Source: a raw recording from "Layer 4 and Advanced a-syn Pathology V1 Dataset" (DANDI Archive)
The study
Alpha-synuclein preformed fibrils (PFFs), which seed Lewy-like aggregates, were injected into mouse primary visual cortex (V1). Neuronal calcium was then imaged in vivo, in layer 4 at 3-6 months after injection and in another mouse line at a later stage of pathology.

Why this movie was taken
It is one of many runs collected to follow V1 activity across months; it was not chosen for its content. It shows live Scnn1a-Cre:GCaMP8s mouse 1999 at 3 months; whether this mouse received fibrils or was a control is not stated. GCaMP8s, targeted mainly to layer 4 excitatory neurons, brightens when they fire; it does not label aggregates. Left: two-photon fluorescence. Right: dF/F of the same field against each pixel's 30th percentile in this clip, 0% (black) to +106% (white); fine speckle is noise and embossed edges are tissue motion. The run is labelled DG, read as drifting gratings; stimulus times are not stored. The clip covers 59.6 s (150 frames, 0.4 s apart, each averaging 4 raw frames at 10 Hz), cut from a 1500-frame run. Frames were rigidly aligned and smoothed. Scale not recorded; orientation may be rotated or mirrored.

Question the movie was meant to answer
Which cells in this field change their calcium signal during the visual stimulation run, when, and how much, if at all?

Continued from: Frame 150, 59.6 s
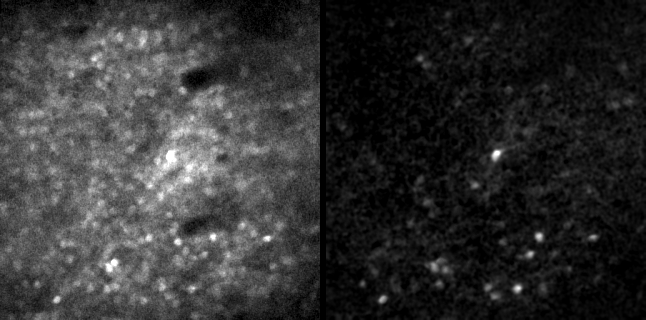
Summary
Layer 4 excitatory neurons normally amplify thalamic visual input through recurrent connections. Here, GCaMP8s shows small sets of neurons taking turns rather than the whole population firing together. About ten scattered somata are active at 0.0 s and wane by 3.2 s. Activity then renews in waves, with a neuron between the gaps and others active from 4.0 s and the adjacent pair beside the lower gap strong from 4.4 to about 10 s. From 14.4 s one neuron at that gap's margin stays high for most of 10 s, joined by a burst in a neuron farther along that side at 22.0 s. Activity passes to the lower corner (27-36 s), the side edge (36-41 s), the lower gap's margin again (46-54 s), and finally a scattered set at 59.6 s. Responses outlasting single transients suggest repeated spiking. The mesh of dendrites and axons dims repeatedly (e.g. 13.6, 21.2, 54.0, 58.4 s). In these dips quiet cells stay sharp and lose less than the mesh, so falling pooled activity is likelier than defocus or a brightness change. In other V1 work, layer 2/3 neuropil also fluctuates coherently over at least 200 µm (PMC5519560). Movement does blur some frames between 38 and 41 s.

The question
Partly. The movie shows which cells change and roughly when, but does not link them to the stimulus. A small, changing minority responds: after removing the field-wide fluctuation, usually about 5-15 sites, and at most 23, exceed 30% at once. Clear examples are the adjacent pair (8.8 s), the margin neuron and the one farther along that side (22.0 s), the two margin neurons (48.0 s) and a neuron between the gaps (59.6 s). The strongest reach or approach the +106% display limit, so their true peaks may be hidden; weaker cells rise only modestly. Rises take one or a few frames, and declines last up to several seconds. A few steps are shared by several cells and the mesh (6.4, 10.8 and 46.4 s), but without stimulus times neither tuning nor evoked activity can be established, and without treatment, no alpha-synuclein effect.

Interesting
1. *Prolonged, recurring activity in one neuron.* The soma at the lower gap's margin flares at 11.6 s, stays high for most of 14.4-26 s, returns to baseline by 30.4 s, then is high again at 46.8-52.4 s. This probably means repeated spiking; slow calcium clearance is possible but would not explain the return and new onset. Confidence is moderate. Targeted electrical recording with imaging would separate them, and control/fibril comparisons would test relevance to pathology.

2. *The same sites are reused.* Besides that soma, the neuron just beyond the gap is bright at 8.8, 11.6, 47-48 and 59.6 s, and one at the far side edge is active at 11-12, 18 and 47-52 s. These are probably the same neurons, perhaps with a repeated preferred stimulus or high excitability. Reuse is fairly certain, its cause unknown. Tracked cells could be aligned to repeated gratings and compared with darkness.

3. *Neighbours brighten together, then separate.* The margin neurons rise together twice (10.8 and 46.4 s) but also fire alone. The adjacent pair fires together at 4-10 s, yet only one member returns at 41 s. This suggests occasional shared input without fixed coupling. Confidence is low, because chance and, for touching cells, light spillover could contribute. Neuropil-corrected correlations against distance, with shuffled controls, would test this; paired recordings could test connections.

